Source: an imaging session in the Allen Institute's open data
# Pictures arriving and leaving: two waves of activity in layer 2/3 of visual cortex in a running mouse

The most active neuron in this patch of primary visual cortex responded when a picture went away. One photograph was flashed 631 times in an hour, and the cell fired 630 times, about 80 ms after the screen had returned to grey. Repetition hardly weakened it. Most of its neighbours, whether they answered a picture's arrival or its departure, failed on most flashes.

Two signals were interleaved in this small population of excitatory cells. The onset signal was strongest for a new picture and faded with repetition. The offset signal said which picture had just left, and did not fade. Onset cells, and that one offset cell, were still subdued if their picture returned within a minute. Apart from that cell, both signals averaged less than half their usual size while the mouse stopped to drink.

## The circuit and the experiment

Excitatory cells in layer 2/3 receive visual input largely through layer 4, combine it with local inhibition and signals about the animal's state, and send the result to other cortical areas. Here 124 of them, 175 µm deep, were imaged 31 times a second with the calcium indicator GCaMP6f in a 135-day-old female mouse. An "event" below is a detected calcium rise, probably most often a short burst of spikes. Absolute delays are uncertain by about 30 ms.

One of eight natural pictures was flashed for 250 ms, followed by 500 ms of grey, over and over. When the picture changed, a prompt lick earned water. About 4% of flashes were omitted. Five minutes of grey came before and after the task, and a short film was repeated at the end. The mouse had learned the task on other pictures and had met these in three earlier sessions, so they were neither new nor long familiar.

This mouse was a runner, with a median speed of 45 cm/s while it worked. For 53 minutes it reported 73% of changes, typically licking after 460 ms, although it also often licked too early. Then it largely gave up both licking and running. Comparisons of response size come from the working period unless stated.

All numbers describe this one session. Response sizes are a group's summed fluorescence response relative to "later repeats", meaning the fifth flash of a picture onward. Ranges in brackets and error bars are 95% intervals.

## 1. A picture evokes one wave when it arrives and another when it leaves

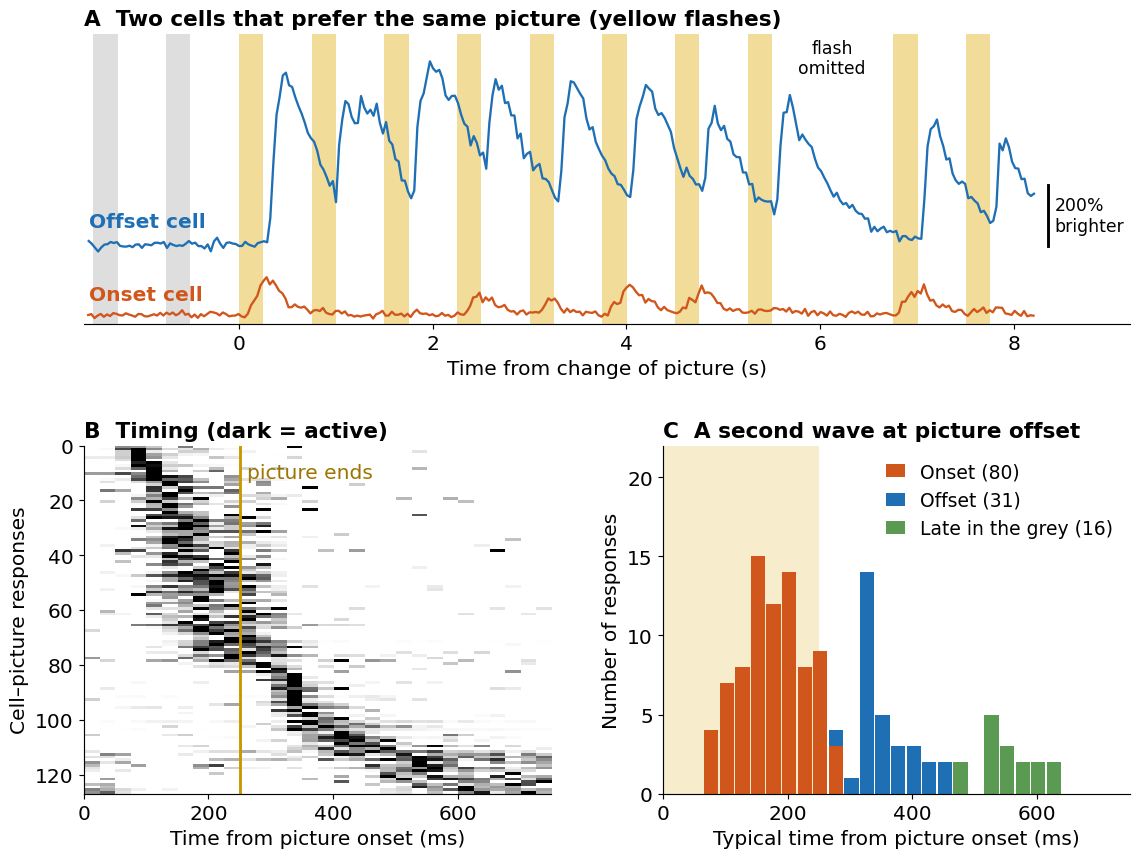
The population was very quiet. The median cell produced 0.8 events a minute, and an average repeated flash, with the grey that followed it, activated 2.4 of the 124 cells. Still, 72 cells (58%) had events locked to the flashes of at least one picture, where scrambled timing yielded two cells at most. Of these, 59 answered only one or two pictures. The typical one fired on about one flash in twenty of its best picture, and only six on at least half.

Fifty-four cells had onset responses, typically 176 ms after the picture appeared, with the fastest near 85 ms. Twenty-three had offset responses, typically 89 ms after it vanished. Seven fired later in the grey interval. Some cells belonged to more than one group. Offset responses were the more punctual: the middle half of their events spanned 35 ms, against 63 ms for onset responses. Both kinds nearly always kept their timing in independent sets of trials.

Onset and offset are partly roles rather than cell types. Ten cells had both kinds of response, nearly always to different pictures. That fits a receptive field with separate regions preferring light and dark. A picture with the matching pattern excites the cell on arrival, and one with the opposite pattern excites it on removal. Rebound from inhibition could contribute too. Neither mechanism was tested, and with only one flash duration, a very delayed onset response cannot be strictly excluded. It is unlikely, because 14 of the 31 offset responses clustered 65 to 95 ms after the picture ended, close to the delay of the fastest onset responses.

## 2. One offset cell supplied a third of the calcium signal

The cell in the opening paragraph, blue in the figure above, typically peaked at almost five times its resting brightness. On nine flashes in ten it began firing between 61 and 98 ms after its picture ended. It accounted for 17% of all events during the task and 35% of their summed size. The five most active cells together supplied 55%.

This cell followed the screen and did not anticipate it. When a flash of its picture was omitted, it stayed silent at the expected time in all 25 cases. Nor was it generally overactive. It was almost silent on the grey screen, and during the film it ranked 73rd of 124, with 0.3% of the activity.

The likely explanation is a chance close match between one picture's disappearance and one receptive field, amplified by the spike threshold and by the indicator's preference for bursts. In a population this sparse, the average response can largely reflect one neuron. That cell is therefore left out of the offset group's response sizes below. Even so, two other cells supply about half of what remains.

## 3. A picture leaves a trace that lasts minutes

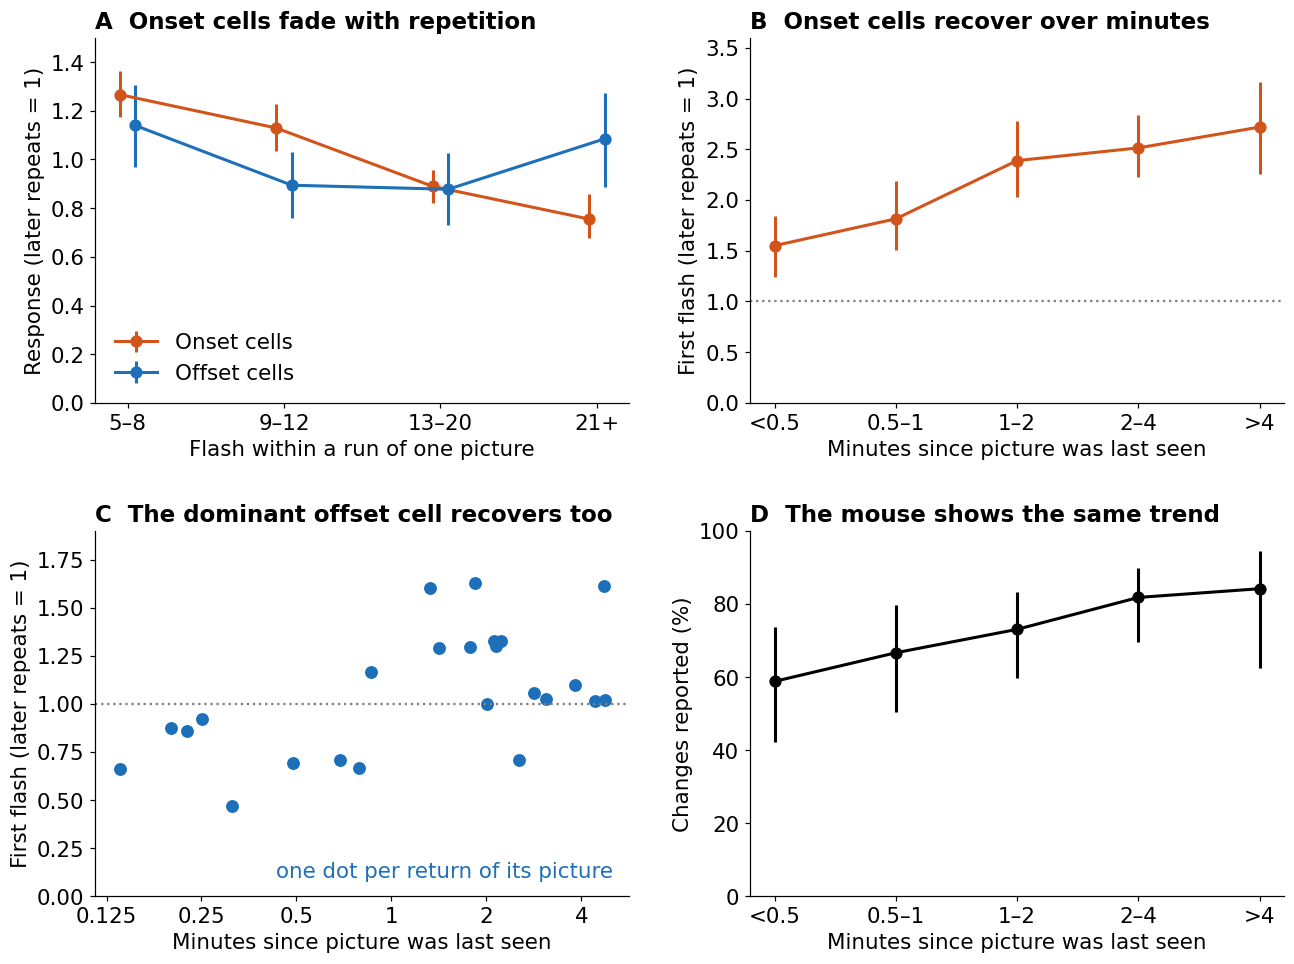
The first flash of a new picture drove onset cells 2.3 times (2.1–2.5) as strongly as later repeats, and 51 of the 54 cells showed this preference. Repeats also slowed them, by a median of 23 ms in the 27 cells active enough to time. This much is expected. Modelling of the same task found that synaptic depression can serve as the memory of the last picture (PLoS Computational Biology, 2021; PMC8480767).

The surprise is how long the memory lasted. Onset responses kept fading through a run of one picture, from 1.27 on flashes five to eight, which include a rebound after drinking, to 0.76 after the twentieth. A single omitted flash lifted the next response only to 1.25. Recovery took minutes, during which other pictures were shown. A picture returning within one minute evoked a first response of 1.8 (1.5–2.0). After more than two minutes away, it evoked 2.7 (2.4–3.0). The longer absence gave the larger response in 47 of 54 cells.

This dependence survived allowing for picture identity, the preceding picture, time in the session, running speed and pupil size (correlation 0.42, p < 0.001). It held for reported and missed changes separately.

The mouse showed the same dependence. It reported 63% of changes to a picture seen within the last minute, and 83% of changes to one absent for over two minutes (p = 0.009). It thus seems to have judged a change partly by how fresh the new picture was. A plausible mechanism is a slowly recovering depression of the inputs that each picture uses, added to a fast one. Slow changes in the cells' own excitability, or adaptation inherited from earlier stages, could look the same.

Offset cells did not fade steadily. Their response was about 1.1 both early and late in a run, and 1.01 after an omission. They responded less to the first flash, at 0.62, probably because the mouse was braking. When it missed the change and kept running, their first response was 1.0 (0.7–1.4).

Yet the offset signal was not free of history. The dominant offset cell averaged 1.08 on first flashes, but gave 0.78 when its picture returned within a minute and 1.14 after more than two (9 and 11 returns, p = 0.003). That is about the same proportional gain as in onset cells. The other offset cells leaned the same way, 0.40 against 0.62, though too noisily to be sure. Fading within a run and the minutes-long trace may therefore be separate processes.

## 4. The circuit turns down while the mouse stops to drink

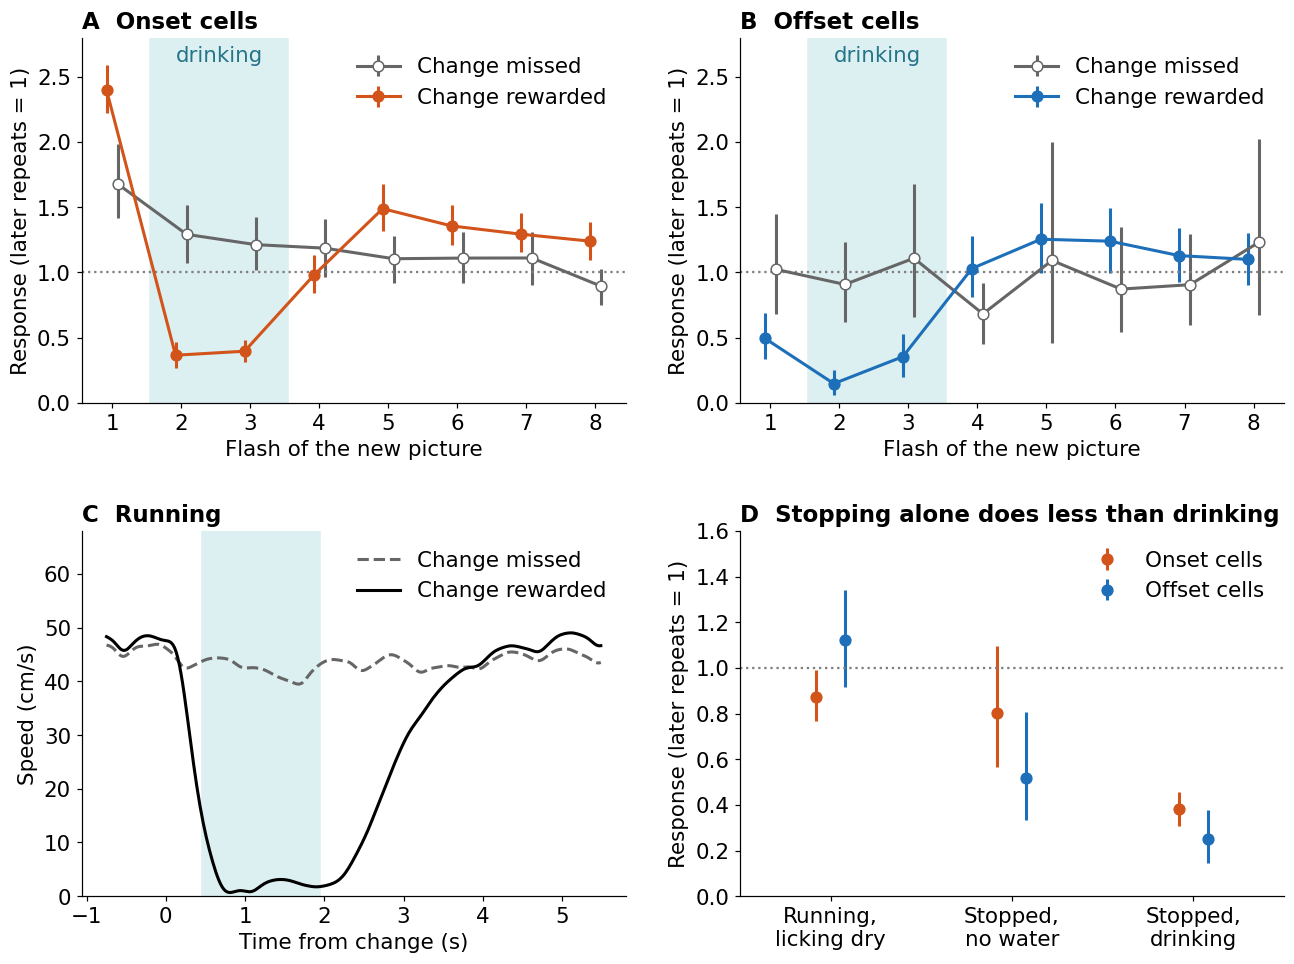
On detecting a change, the mouse braked from 47 cm/s to almost nothing within about 0.7 s. It drank, and was running again about three seconds after the change. The second and third flashes fell in this pause. Onset responses to them dropped to 0.41 (0.34–0.48) and offset responses to 0.25 (0.15–0.36). After missed changes, the same flashes evoked 1.19 and 0.97. Only 0.3 cells fired while each picture was on the screen during drinking, against 1.1 after a miss.

The deep drop after the first flash is therefore only partly adaptation. As running resumed, onset cells rebounded to 1.47 on the fifth flash, compared with 1.01 after a miss.

The suppression began early enough to catch the offset response to the first flash, which arrives in mid-brake. Water was not needed for this. When the mouse braked and licked wrongly at a repeated picture, offset responses fell to 0.60, while the earlier onset responses were unaffected.

The eye stayed open during the pause, and the drop remained when gaze was steady. Quiet cells changed their resting brightness by only about 1%, which argues against loss of focus. Fully subtracting the glow of the surrounding axons and dendrites, the neuropil, left onset responses at 0.49. The dominant offset cell fired on all 49 such flashes of its picture, at 0.93 of its usual size, so visual input was still arriving.

Neither licking nor stopping alone reproduced the whole drop. Licking while running left onset responses at 0.88. On 69 flashes during brief stops without water, onset responses were 0.80 (0.57–1.10) and offset responses 0.52, and 1.4 cells still fired per picture. Onset responses were lower, about 0.5, just after an abrupt brake. Standing still late in the session brought them to 0.55, against 1.23 during bouts of running, but gaze had shifted and offset responses did not clearly fall.

Locomotion is known to strengthen visual responses in these cells, through interneuron interactions more complex than simple disinhibition (eLife, 2016, PMC5030095; Neuron, 2018, PMC5946730). Losing that support probably explains part of the drop, and drinking seems to add a suppression of its own. One guess is a dip in arousal, since the pupil shrank 7% in area during drinking but not after unrewarded brakes. Cells near threshold would then fall silent, while an overwhelmingly driven cell carries on.

## 5. The cortex registered a change that the mouse ignored

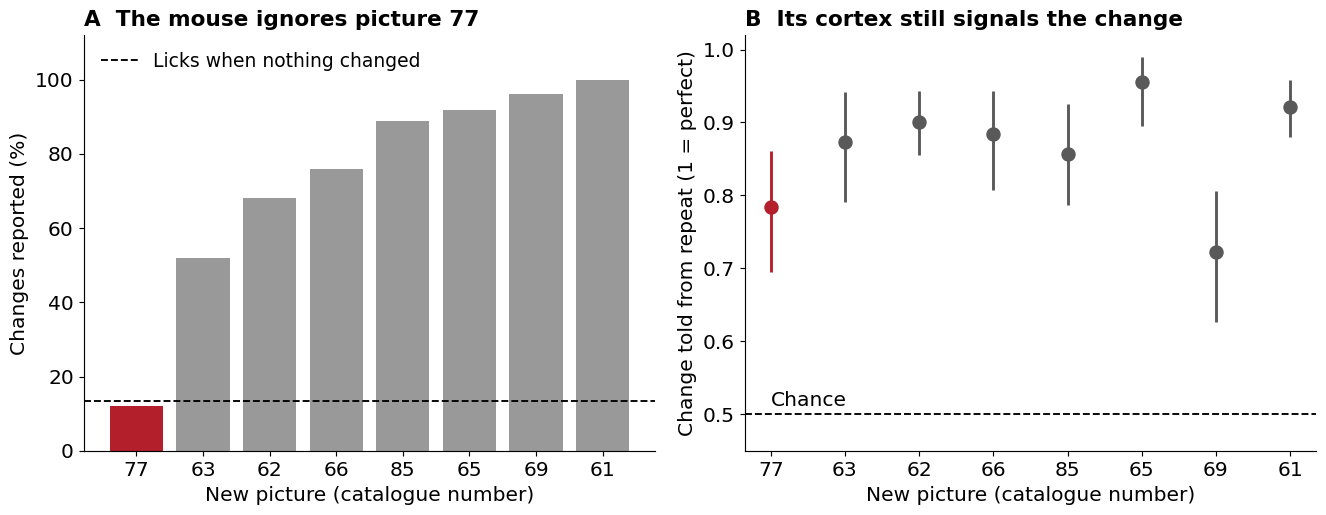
The mouse had a striking blind spot. It reported only 3 of 25 changes to picture 77, no better than its 4 licks in 30 trials when nothing changed. It reported 82% of changes to the other pictures, and 24 of 25 changes away from picture 77. The same pairs of pictures were thus easy in one direction and nearly impossible in the other. Asymmetries of this kind are known in the task and are partly reproduced by a model with adapting synapses (PMC8480767).

Yet this patch of cortex did signal the arrival of picture 77. On held-out trials, its activity during the flash ranked such a change above a repeat 78% of the time (69–86%), where chance is 50%. The figure was 77% for the missed changes alone. Picture 69 scored only 72%, and the mouse reported it on 96% of trials. Across the eight pictures, the local signal did not reliably predict performance.

Some evidence does link local activity to detection. Picture 77 recruited the fewest cells on its first flash, 1.8 on average, against 2.7 to 8.0 for the others. For a given picture, reported changes recruited 4.3 cells and missed ones 2.8 (p < 0.01). The gap was already present within 150 ms, well before the lick, though braking was just beginning. The neuropil response differed much less between the two kinds of trial.

One guess is that the decision depends on the total burst of firing across visual cortex, and that picture 77 rarely lifts this above the animal's threshold. A field this small sees only part of each picture, so it cannot establish where the signal was lost.

## 6. Omissions excite three cells that already like grey

Most cells did nothing when a flash failed to appear. Offset cells produced one event at the expected moment, where real flashes would have produced about 77. Only three of the 124 cells fired significantly more during omissions than during flashes. The two clearest each fired on 44 of 199 omissions, and their fluorescence stayed high until the next picture cut it off.

These three were among the five most active cells on the grey screen before the task, when 72 cells produced no events at all. The simplest reading is that pictures inhibit them and a longer gap releases them. Electrical recordings in this task likewise found firing in visual cortex that ramps through an omission with no distinct response at the expected time (Science Advances, 2025; PMC12094227).

The three fired 1.5 to 2.4 times as often during omissions as on that steady grey. Faster running in the task may contribute, since all three were much quieter on the final grey screen, when the mouse mostly stood still. They could also be rebounding, or benefiting from VIP interneurons, which inhibit other inhibitory cells and ramp up during omissions of familiar pictures (eLife, 2020; PMC7043888). Nothing here requires a prediction of the missing picture.

## 7. Preferences hold while response strength wanders

Cells kept their favourite picture. Of the 67 with onset or offset responses, 56 preferred the same picture in both halves of the working period. That is as good as the 57 that agreed between interleaved sets of trials. Among the 23 most reliable cells, 22 kept their preference.

Strength was less stable. Ten of those 23 drifted significantly, six upward and four downward, with some changing about fourfold. Part of this is probably optical. Over the whole session the tissue slid sideways by more than two cell widths, and 42 cells changed resting brightness by over 20%. Cells that brightened tended to gain response (correlation 0.40 across the 67). But one cell nearly quadrupled its response at constant brightness. The pupil also grew 21% in area between halves, so changing arousal is a candidate. The session cannot show that this drift was plasticity.

Silence during the task did not mean that a cell was blind. The film reliably drove 20 of the 52 cells that had ignored all eight pictures, a share similar to the 34 of 72 that had responded. A cell's event rate in the task barely predicted its rate in the film (correlation 0.12), although by then the tissue had shifted and the mouse was mostly still.

The largest recruitments came when stimulation followed five minutes of grey. The session's first flash activated 21 cells, against about eight for later changes to that picture. The film's opening, after which the mouse broke into a run, activated 48, against 5 to 15 on its later repeats. These are single occasions, and arousal may have contributed, but they fit a circuit that needs minutes of rest to regain its full response.

## What this patch of cortex conveys

Which cell fires identifies the picture, and this mapping held through the working period. When it fires distinguishes arrival from departure. How strongly it fires depends on whether the mouse is running or drinking and, in onset cells and at least one offset cell, on the last few minutes of viewing. The mouse shared that bias toward pictures it had not seen for a while. It is tempting to guess that downstream areas could use the adapting onset wave to detect change and the steadier offset wave to keep track of identity. This session shows only that both signals were available.

